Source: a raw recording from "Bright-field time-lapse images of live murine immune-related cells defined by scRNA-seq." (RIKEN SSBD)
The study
Single live mouse cells were filmed in bright field (Nikon Ti2-E, 20x objective), then isolated by an automated cell picker and profiled by single-cell RNA sequencing, which gave each cell its type. One set covers three cell lines (T cell, leukemia, hematopoietic progenitor), the other primary blood mononuclear cells.

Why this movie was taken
It is one of many recordings in a collection pairing label-free images with sequencing-defined cell types; it was not chosen for any event. It shows one cell assigned to the T cell line, apparently imaged in a mixture of the three lines (inferred from the file name). Greyscale transmitted light, one focal plane; brightness is optical contrast and depends on focus, not a reporter. 30 frames, 1 min apart, 0 to 29 min. The field is a 32 x 32 µm crop, enlarged 4x (bicubic) from 100 x 100 px, so true sampling is 0.32 µm per pixel (0.08 µm as shown). Contrast is fixed; no frames were dropped or averaged. The crop appears re-centred on the cell in each frame (inferred), so travel cannot be read. No treatment is recorded; medium, temperature and substrate are unknown.

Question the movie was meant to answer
What do the outline, surface and internal texture of a cell of this type look like in bright field, and how, if at all, do they vary over 29 min?

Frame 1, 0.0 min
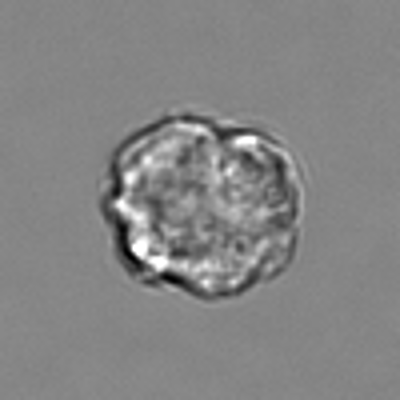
This is a single mouse T-line cell, and its shape is set by a contest between its actin-myosin cortex and the pressure of the cytoplasm. In lymphocytes generally, the cortex is a thin contractile shell tied to the membrane by ERM proteins. Where it weakens or detaches, cytoplasm pushes out a smooth bleb. Where actin polymerises against the membrane, a ruffle or lobe forms. A large nucleus normally fills most of the cell, with mitochondria and vesicles packed into the remaining cytoplasm. Nothing is labelled or deliberately perturbed, so the recording asks how much this surface and interior remodel spontaneously over half an hour.

At the start the cell is about 15 µm across, large for a resting lymphocyte but plausible for a proliferating line. It is broadly round without a drawn-out tail, so it is not clearly polarised for migration. Its edge is scalloped: a notch separates two broad lobes, and smaller bulges sit on the opposite and lateral margins. Cortical tension is therefore probably uneven, though one frame cannot separate blebs from ruffles or folds. The continuous, refractile margin and textured interior suggest an intact cell. The granular texture probably mixes organelles and chromatin; no nuclear boundary can be traced with confidence, and the bright patches along one margin could be curved membrane or dense granules.

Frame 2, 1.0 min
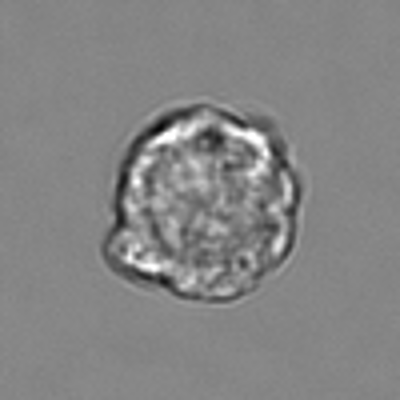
The cortex is remodelling within a minute: the cell has lost the deep notch between its two broad lobes, and a rounded lobe about 6 µm across its base now bulges about 2 µm from the roughly opposite margin. Overall size is about the same, so the cell has probably redistributed cytoplasm rather than swollen. Local cortical weakening, with contraction elsewhere driving cytoplasm outward, would explain this. In other cells blebs expand in seconds and retract over a minute or two, so one-minute sampling could miss whole cycles.

The new lobe contains granular material, so it is not a freshly inflated, clear bleb; organelles have either entered it or were already there, since bright patches marked this margin earlier. An actin-driven lobe remains possible, as does rolling of a loosely attached cell, which would bring different surface into profile. A faint curved line separates the lobe from the finer-textured interior and may be the nuclear edge, though this is tentative.

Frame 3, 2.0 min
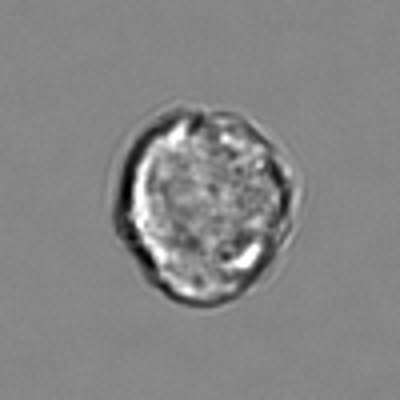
The cell has taken back the granular lobe within a minute, leaving that flank as a nearly smooth arc. This speed fits bleb retraction: in other cells, actin reassembles under the bulging membrane and myosin II pulls it in. It also suits an actin-driven lobe collapsing, so it does not settle the mechanism. The cell is now slightly oval, about 14 by 16 µm, and its profile has shrunk by about a tenth, probably more than the lobe alone accounted for. The lobe's contents probably returned to a body that also drew in or became taller, since volume cannot be read from one plane.

Protrusion has not stopped. On the opposite side, a thin, pale-walled contour now lies outside the dark cell edge, perhaps a small clear bleb or a thin membrane fold, and a narrow cleft indents one end of the cell. The interior texture has also rearranged, and the line I tentatively called the nuclear edge cannot be followed. Rolling or a focus change therefore remains a serious alternative, and could also account for the broader refractile band along the smoothed flank.

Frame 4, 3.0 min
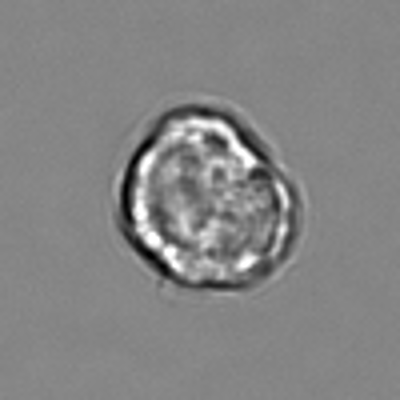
The cell has moved its protrusive activity to new sectors of the cortex. The end that had a narrow cleft is now a smooth dome, while the opposite end has flattened and the long axis has shortened by about 1 µm. Uneven contraction, pushing cytoplasm toward the more yielding cortex, would explain this exchange.

Between these ends, the flank that carried the thin pale contour now bulges as a broad lobe with a continuous dark edge. A dark arc about 7 µm long runs roughly 1 µm inside it. In other blebbing cells the membrane can lift off and leave the old cortex behind, so this arc could be cortex beneath a shallow bleb; a membrane fold, the nuclear edge or a focus fringe is also possible.

The flank that took back the granular lobe stays mostly smooth, and a bright patch persists near its earlier site by the flattened end. This weakens whole-cell rolling as the main cause, though tilting remains possible.

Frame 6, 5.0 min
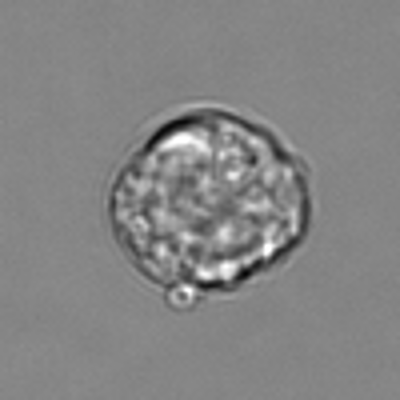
The cell has pushed out a thin process and then remodelled it within about two minutes. At 4 min a tapered spike about 3 µm long pointed away from the flattened end, where only a faint speck lay at 3 min. Now a rounded, ring-like body about 2 µm across touches the same site. The spike probably shortened and swelled at its tip, as a membrane tether can, or a small bleb formed at its base. An end-on view of the process, or a shed vesicle still stuck to the surface, is also possible.

The flank that retracted the granular lobe is bulging again, now with a thin edge and granules close beneath it, while its broad refractile band is gone. The cell is about 2 µm wider across its flanks but slightly shorter, so redistribution or flattening can explain this without swelling. The dark arc inside the opposite lobe has vanished, which would fit cortex reassembling at a bleb's membrane, but a focus change or tilt could also remove it.

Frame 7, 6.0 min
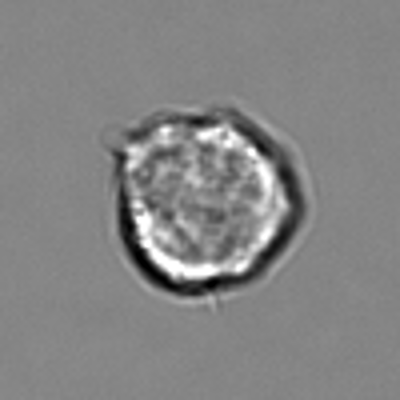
The cell has evened out into a rounder body without visibly shrinking. The scalloped flanks have given way to a more regular outline about 15 to 16 µm across with a few blunt corners, and the flank that bulged with a thin edge at 5 min now has a thick, refractile rim. More uniform cortical contraction could pull the surface even and steepen the cell's sides, producing the strong rim now seen around most of the margin. However, the profile area is essentially unchanged, so the cell as a whole has not become more compact. Because the rim and interior changed almost everywhere at once, a focus shift or a rise off the substrate could do the same, so rim thickness is a weak guide to local cortical state.

The cell no longer carries the ring-like body at its former site. A spike about 1 µm long lies some 2.5 µm along the margin, and a faint loop projects from a new corner near the opposite end. Reabsorption, shedding or rotation could explain this; the frames cannot show whether either projection is the earlier structure.

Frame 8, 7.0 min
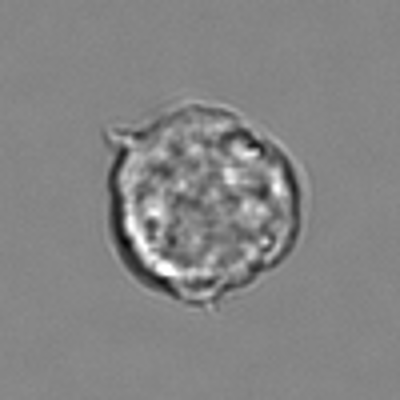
The cell did not hold its rounder, evenly rimmed state: within a minute the cortex has yielded again in several sectors. Around the short spike, a shallow, mostly clear bulge about 4 µm wide has formed, with a dark arc about 1 µm inside its edge. This resembles the layered margin seen at 3 min and would fit membrane lifting off older cortex, though a fold could look the same.

At the opposite end the cell now has a thin-edged dome, and the faint corner loop has become a distinct tapered process about 2 µm long, probably an actin-supported or pulled-out membrane projection. Both projections kept their sites, which argues against much in-plane rotation over this minute.

The thick refractile rim survives on only one flank, so a uniform focus shift alone cannot explain the change; uneven relaxation or tilting could. A strong curved boundary beside the dome may be an infolded surface or a vacuole, and a small ring-like body near the far flank is possibly a vesicle.

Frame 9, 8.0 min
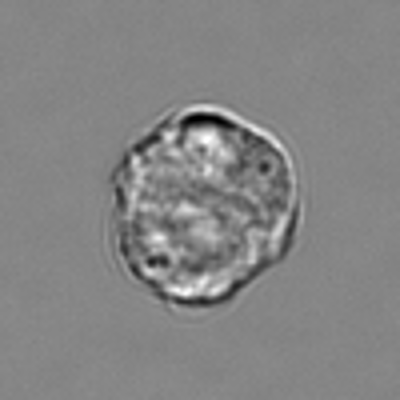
The cell has drawn in its most prominent projections and has probably also turned on its support. The 2 µm tapered process is reduced to at most a faint spur, and the short spike and its clear bulge are gone, leaving a continuous margin. The body is slightly smaller in profile, at about 14 by 16 µm. Renewed cortical contraction and reattachment of membrane to cortex would explain this, as would projections tilting out of profile.

Three landmarks suggest an in-plane turn of about 30°: a pair of dark granules, the bright flank and the strong curved boundary seem displaced in the same direction. If these matches are right, the boundary, now a thick dark crescent at the margin, belongs to a persistent fold or vacuole rather than a new bleb. Not everything fits, so remodelling continues too: a smooth, finely textured bulge now holds one dark round granule, possibly a lysosome or lipid droplet.

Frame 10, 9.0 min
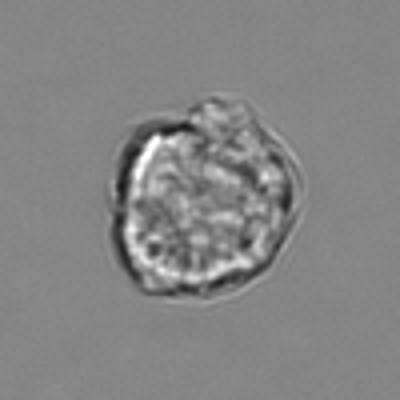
The cell has pushed out a new granular lobe within a minute, about 5 µm wide and 2 to 3 µm tall, close to where the dark crescent lay. A sharp notch marks one side of its base, where the thick rim stops abruptly. Local cortical weakening with contraction elsewhere could have driven organelle-bearing cytoplasm outward. Its uneven, granular surface also fits an actin-driven ruffle or lobe, and makes a freshly inflated, clear bleb less likely.

From the notch around the adjoining flank, the body has a smoother, steeper-looking margin with a strong refractile band, whereas the flank on the lobe's other side is thin-edged. This may reflect uneven contraction, but tilt or a focus change could also produce it. A dark granule remains near the earlier pair's site, so a large in-plane turn is unlikely this minute. The crescent's loss weakens my earlier suggestion of a persistent fold or vacuole: it may have opened into the lobe or tilted from view.

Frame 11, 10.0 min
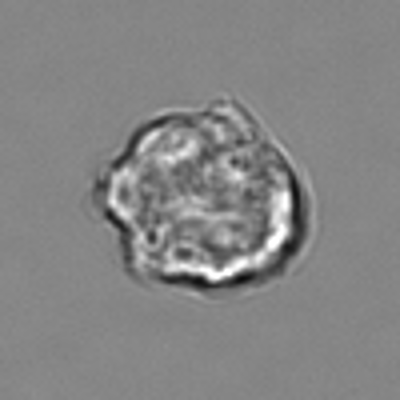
The cell has largely taken back the granular lobe within a minute and yielded at a new sector. Only a low, pointed fold about 1 to 2 µm high remains at the lobe's site, and the notch at its base has smoothed out, as expected if cortical contraction returned its contents to the body. The adjoining flank, steep and strongly rimmed at 9 min, now carries a blunt bulge about 4 to 5 µm wide and 2 µm tall, tipped by a small dark projection and bordered by a concave stretch of margin. If the earlier rim marked contraction, that state was short-lived.

The strong refractile band now lies on the opposite flank, previously thin-edged. Cortical tension may have shifted, but this side-to-side exchange, with much of the interior texture changed, also fits tilting. A dark granule stays within about 1 µm of its earlier position, so a large in-plane turn is unlikely. The cell is longer along one axis and shorter across the other, consistent with redistribution rather than swelling.

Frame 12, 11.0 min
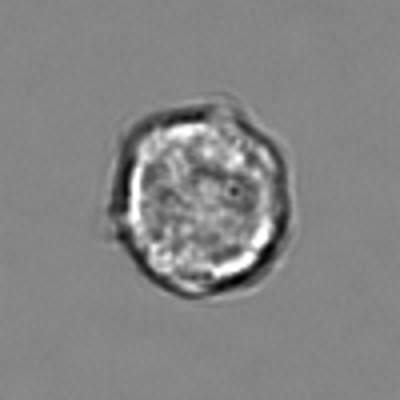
The cell has drawn itself back into a compact, rounder body within a minute. It has a strong rim as at 6 min, but this time its profile has also shrunk, by about 7%. The blunt bulge is gone and the concave stretch beside it is now convex, narrowing the cell from about 16 to 14 µm along that axis while the other axis is similar or slightly longer. More uniform cortical contraction could pull in protrusions and make the body taller, reducing its profile without loss of volume. The strong rim now lies on opposing flanks, which simple tilting explains poorly, though a focus change or lifting could still contribute.

The cortex is not uniform: the pointed fold has become a low, pale, clear bump about 2 µm wide where the dark rim is interrupted, perhaps a small bleb. A dark nub persists near the former bulge, about 2 µm farther along the margin, and may be the earlier tip. The sharp, haloed granule inside could be the previous one moved or another entering focus.

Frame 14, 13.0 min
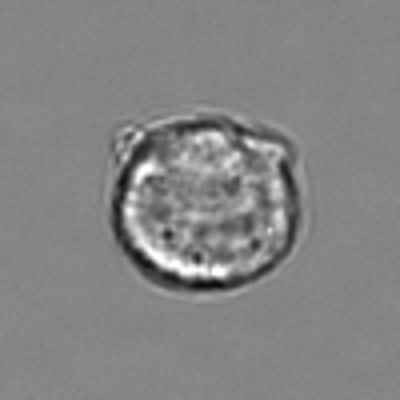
The cell has probably inflated a bleb and begun taking it back within two minutes. At 12 min the flank that had a thick rim at 11 min carried a pale, thin-edged bulge about 5 to 6 µm wide, with a curved line across its base that could be the old cortex. By 13 min a dark margin runs beneath the site, and only a crumpled, ring-like remnant about 2 to 3 µm across sits outside it. Wrinkling fits membrane drawn in as cortex reassembles, although a collapsing ruffle or a vesicle left attached could look similar.

A neighbouring shoulder, already bulging slightly at 12 min, is now an angular lobe about 4 µm wide with a dark line at its base, so the cortex is yielding there too. The far side stays smooth and strongly rimmed, suggesting protrusion is confined to one half for now. Overall, the body has shortened from about 15.5 to 14 µm along its former long axis. A dark granule on the rimmed side shifted only about 1 µm after 12 min, which argues against a large in-plane turn in that minute.

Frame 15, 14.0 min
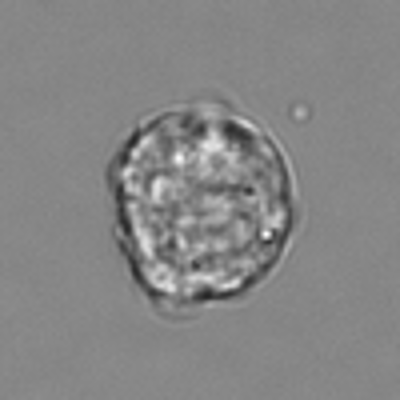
The cell has resolved both protrusions on its active half within a minute, and now yields at two other sites. The crumpled remnant is gone and the angular lobe has become a smooth, thin-edged arc, consistent with reabsorption and renewed cortical contraction. Between their former sites, a pale, clear cap about 4 µm wide and just over 1 µm tall now lies outside the dark margin. At the opposite end the strong rim has broken up, and a fainter pale bulge of similar width stands outside it. Both resemble shallow blebs over older cortex, though out-of-focus folds could look alike. Protrusion is therefore not confined to one half, as I suggested at 13 min.

The cell's profile has lengthened by about 2 µm between these ends, roughly half of it in the two bulges, with little change in width. The body may have flattened or relaxed; a focus change could also thin the rim. One dark granule barely moved, arguing against a large in-plane turn. A round particle about 1 µm across now lies some 3 µm off the cell: possibly a shed vesicle, but its release was not seen and it could be drifting debris.

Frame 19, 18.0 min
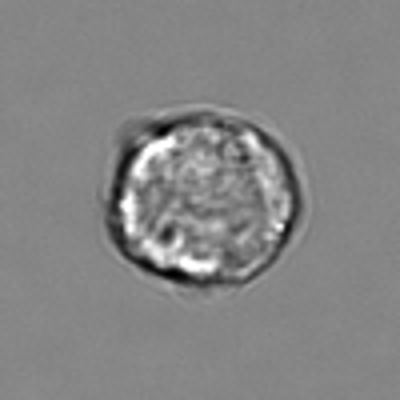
The cell has passed through its most vigorous protrusive phase since 9 min, then contracted again. At 15 min a clear, rounded bulge about 5 µm wide and 2.5 µm tall had risen within about 2 µm of the pale cap seen on the active half at 14 min, with a curved boundary across its base. It may be that cap enlarged, and supports a pressure-driven bleb over older cortex, while the fainter bulge at the other end had gone. Beside the new bulge, a granular, ragged lobe arose that would better suit an actin-driven ruffle, so both kinds of protrusion may coexist.

By 16 min the bleb was gone, the lobe had become crumpled folds farther along the margin, and a flap-like double edge had opened at the opposite end. At 17 min only angular corners and layered margins remained. Now the body is rounder and strongly rimmed, as at 6 and 11 min, with one faint projection left. Whole-cortex contraction could explain this recurring state, though focus or lifting may add to it.

A dark body kept its place from 16 min, arguing against a large in-plane turn. The detached particle had left by 15 min, so its origin remains unknown.

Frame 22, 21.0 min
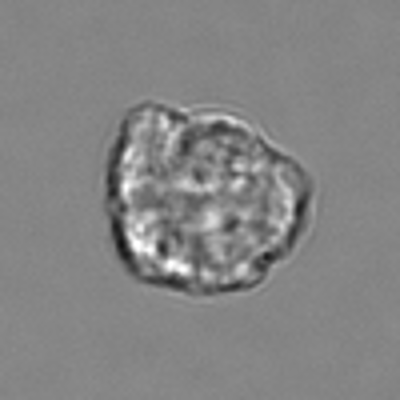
The cell has left its compact state and now yields in several sectors, one of which stayed active throughout. The flank with the faint projection at 18 min raised crumpled, pointed folds beside it at 19 min, kept only small nubs at 20 min, and now carries a granular lobe about 5 µm wide. Repeated protrusion there suggests persistent local actin activity or a weak cortex.

Beside the lobe, a thin-edged clear cap about 5 to 6 µm wide lies over a dark arc roughly 1 µm inside, probably a shallow bleb over older cortex, though a nuclear edge or fold could produce the arc. This repeats the pairing of clear and granular protrusions at 15 min. A separate flank bulged at 20 min and is now an angular shoulder bordered by a notch.

The thick rim has mostly thinned, fitting relaxation or flattening, or a focus change. A dark body stayed within about 2 µm of its site, so a large in-plane turn is unlikely.

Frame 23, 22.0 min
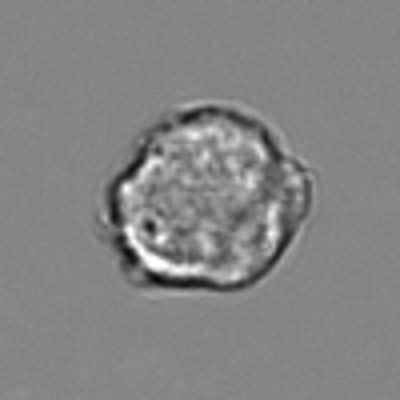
The cell has taken back its granular lobe within a minute and evened out that side of its outline, without reducing its overall profile. The lobe's flank has moved inward by roughly 1.5 to 2 µm, leaving a slightly faceted, dark-rimmed margin, as expected if cortical contraction returned its contents.

Where the clear cap lay over a dark arc at 21 min, a dark margin now runs close to the cap's former outer edge. That fits actin cortex reassembling beneath the bleb's membrane, although a focus change could darken the edge too.

Contraction is not uniform. The angular shoulder is now a rounded, thin-edged lobe about 5 µm wide and 2 µm tall; its tip has barely advanced, so it probably stands out partly because the adjoining margin tightened. The notch below it has smoothed out. Opposite, small blurred projections lie outside a strongly refractile flank, perhaps folds or tiny blebs. The dark body nearby shifted about 2 µm, if it is the same one, so some turning or tilt remains possible.

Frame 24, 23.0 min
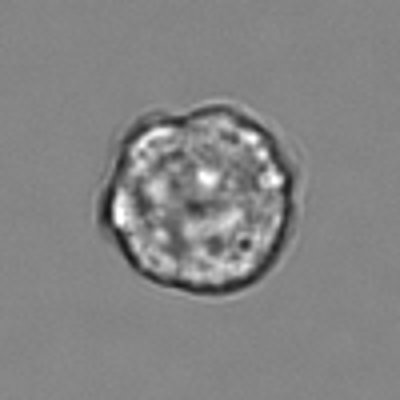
The cell has redistributed into its roundest outline so far, about 15 by 16 µm, with no loss of profile. The thin-edged lobe is now almost gone: a dark margin crosses its site, and that axis has shortened by roughly 1 µm while an oblique axis lengthened by about as much. Actin reassembly and myosin-driven retraction would explain this, with the displaced cytoplasm filling other sectors. A faint contour remains about 1 µm outside the margin, so a shallow bleb or fold may persist out of focus. A dark nub on the opposite flank and a shallow notch between two low arcs show that tension is not perfectly even.

The interior has changed too, with coarser bright and dark patches. The dark body followed on one flank until 22 min is no longer distinct, while a sharp granule lies on the other side, about 2 µm from where a second body sat at 21 min. It is more probably that second body than the first one crossing nearly 8 µm in a minute. A focus change or slight rolling could explain these exchanges and the new texture. The broad refractile band has broken up although the outline became rounder, which weakens my use of that band as a sign of contraction.

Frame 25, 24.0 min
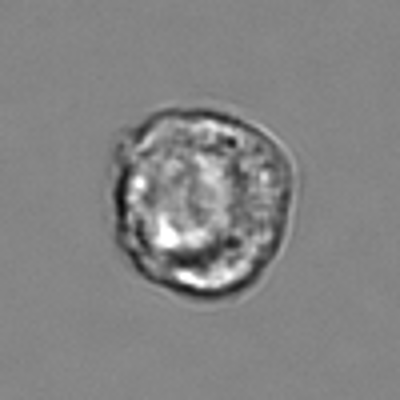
The cell has drawn in slightly, to about 14 by 16 µm with some 6% less profile, but its cortex has relaxed on one flank. Where a faint contour lay outside the dark margin at 23 min, a broad, thin-edged arc now forms the border, with fine granular cytoplasm close beneath it. The earlier shallow bleb may have filled and merged with the body, although a focus change could thin the edge too. The neighbouring notch has smoothed out, while on the opposite flank the dark rim is broken by a small blurred fold and layered lower down, so membrane is still being remodelled there.

Inside, a rounded, smoother region about 6 to 7 µm across is now partly bordered by a thick dark crescent. This could be the nucleus with organelles crowded around it, but a surface infolding or vacuole could look similar. Two dark bodies probably match ones seen a minute ago and moved only about 1 µm or less, arguing against a large in-plane turn; focus or slight tilt may explain much of the new texture.

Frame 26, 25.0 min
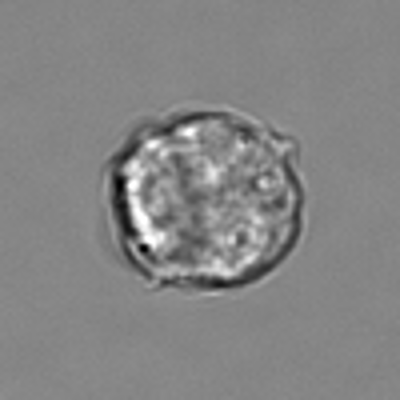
The cell has rebuilt a firmer margin along the flank that relaxed at 24 min, as expected if actin cortex reassembled beneath its membrane: a continuous dark edge now replaces most of the thin-edged arc. That flank has not been pulled inward. The cell is about 1 to 1.5 µm wider across it and about 1 µm shorter on the other axis, so cytoplasm was probably redistributed. At one end of the arc the membrane has pinched into an angular projection about 1 µm tall, perhaps a ruffle or a bleb remnant. A tiny spur marks a corner on the far side.

The thick crescent and the smoother region it bordered are gone, which weakens my suggestion that they outlined the nucleus; a transient infolding or a focus change fits better. A bright spot and a nearby dark body stayed within about 1 µm, arguing against a large in-plane turn. The broad refractile band and sharp dark granule on the opposite flank could reflect local steepening, slight tilt or refocusing.

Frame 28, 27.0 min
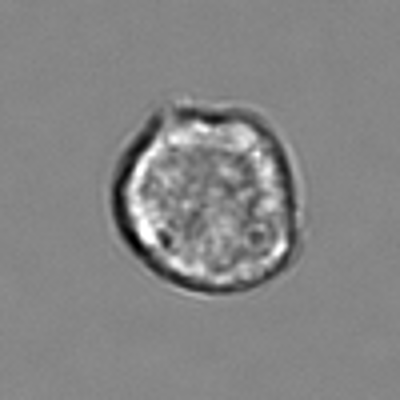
The cell has first drawn in and then spread slightly again while its rim became even. At 26 min the angular projection was gone and the profile was about 5% smaller than at 25 min, among the smallest and roundest outlines of the movie, yet the edge there was still broken and layered. By 27 min a continuous dark margin runs along a straightened flank and most of the surface is smooth and strongly rimmed, as at 6, 11 and 18 min, while the profile has recovered its 25-min size. Projections therefore went first and the even rim followed, as expected if the cortex withdrew membrane and then reassembled beneath it. Because the rim thickened as the profile grew, general tightening is a poor explanation for it, and focus or lifting could account for much of it. Compared with 25 min, the cell is narrower on one axis and longer on another, so redistribution is enough to explain the new shape.

One site resists: a step in the margin at 25 min has become a gap about 1 µm wide with a faint projection outside, beside a shallow dent. It may be a local cortical defect or a membrane fold.

A bright band now surrounds finely textured contents roughly 10 µm across. These could include the nucleus, but the rim's optics may produce the band. Two dark bodies shifted only about 1 to 2 µm, arguing against a large in-plane turn.

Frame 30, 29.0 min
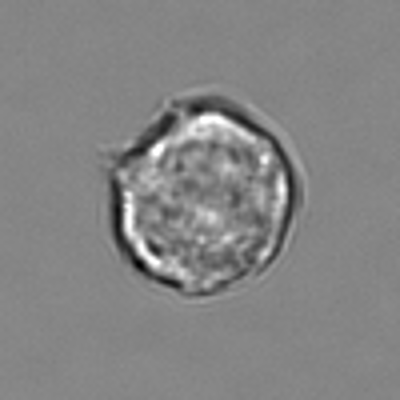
The cell broke its smooth, evenly rimmed state within a minute at the very site that had resisted closure. By 28 min a pale-edged lobe about 4 to 5 µm wide and 2 to 3 µm tall rose where the gap lay, which strengthens my reading of a local cortical defect. Bright streaks inside it fit organelle-bearing cytoplasm or folded membrane more than a clear bleb.

By 29 min the cell has taken the lobe back. A straight to slightly concave, dark-rimmed stretch now spans that flank, probably tightened by contraction, with a small gap at one end and wispy projections at the other. The formerly dented margin has become a dome, lengthening the body by about 1 µm since 27 min. The opposite end is thin-edged and stepped. One dark body shifted only about 1 µm, arguing against a large in-plane turn.

Over 29 min the cell repeatedly protruded and contracted. It did not settle into a stable polarity, did not shrink progressively and did not divide. Label-free images leave the mechanism open.

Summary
This T-line cell's shape reflects a balance between its contractile actin-myosin cortex and cytoplasmic pressure. In other cells, weakened cortex lets blebs inflate for 10–30 s until actin reassembles and the cortex retracts them over 1–2 min (PMC4632591), while actin polymerisation drives ruffles and lobes. Here the cell remodelled its surface throughout. It raised and withdrew granular lobes within about one to two minutes (1–2, 9–10, 21–22 and 28–29 min). It also formed clear, thin-edged bulges or caps, probably blebs, at 12, 14, 15 and 21 min, and extended thin processes at 4 and 7 min. Between these bursts its outline became smoother and strongly rimmed at 6, 11, 18 and 27 min. The profile shrank clearly with this change only at 11 min, so broader cortical contraction is possible but focus or lifting may explain much of the rim. The cell stayed about 14–17 µm across, and its profile area varied by less than a tenth around its mean without a trend, so cytoplasm was probably redistributed rather than gained or lost. The cell did not divide, and no stable polarity emerged. Tilt, rolling and one-minute sampling leave the mechanisms open.

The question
Partly answered. The cell keeps a roughly round body without a sustained tail, but its outline varies from scalloped (0 min) to even and blunt-cornered (6 min), bumped (11 min), lobed (22 min) and straight-flanked (29 min). Its surface carries transient lobes, clear bulges, folds and short processes, changing within a minute. Its interior stays granular, with occasional dark bodies and changing bright patches; no nuclear boundary can be followed. Outline changes are clear in these frames. Rim and texture changes are less secure because focus or tilt could produce them: in a progenitor-line cell from the same set, rim contrast reversed while the outline stayed round. Three other T-line cells in the set were also roundish and tailless with small, shifting lobes, whereas one leukemia-line cell kept a knob-like tail. These few examples suggest a shared look but cannot define the type.

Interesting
1. The cell returned to a smoother, strongly rimmed state at 6, 11, 18 and 27 min. This could reflect irregular, cell-wide contractile pulses, but confidence is low: the four episodes show no fixed period, rim thickness did not track profile area, and the smaller, round outline at 26 min had a broken rim. Fast z-stacks with myosin or RhoA reporters, with and without ROCK inhibition, would separate contraction from focus.

2. Clear caps and granular lobes arose side by side at 15 and 21 min. Pressure-driven blebs and actin-driven ruffles may coexist in neighbouring cortex. Confidence is moderate for two appearances, low for two mechanisms. Membrane and F-actin imaging every few seconds, with Arp2/3 or myosin inhibition, could separate them.

3. Some sites seemed prone to repeated protrusion: one flank was active through 18–21 min, and the gap at 27 min became a lobe at 28 min. This could reflect persistent weak cortex or local actin activity. Confidence is moderate over minutes, low for longer because the cell may roll. Tracking ezrin and actin in three dimensions, with fixed surface landmarks, would test whether local cortex predicts protrusion.

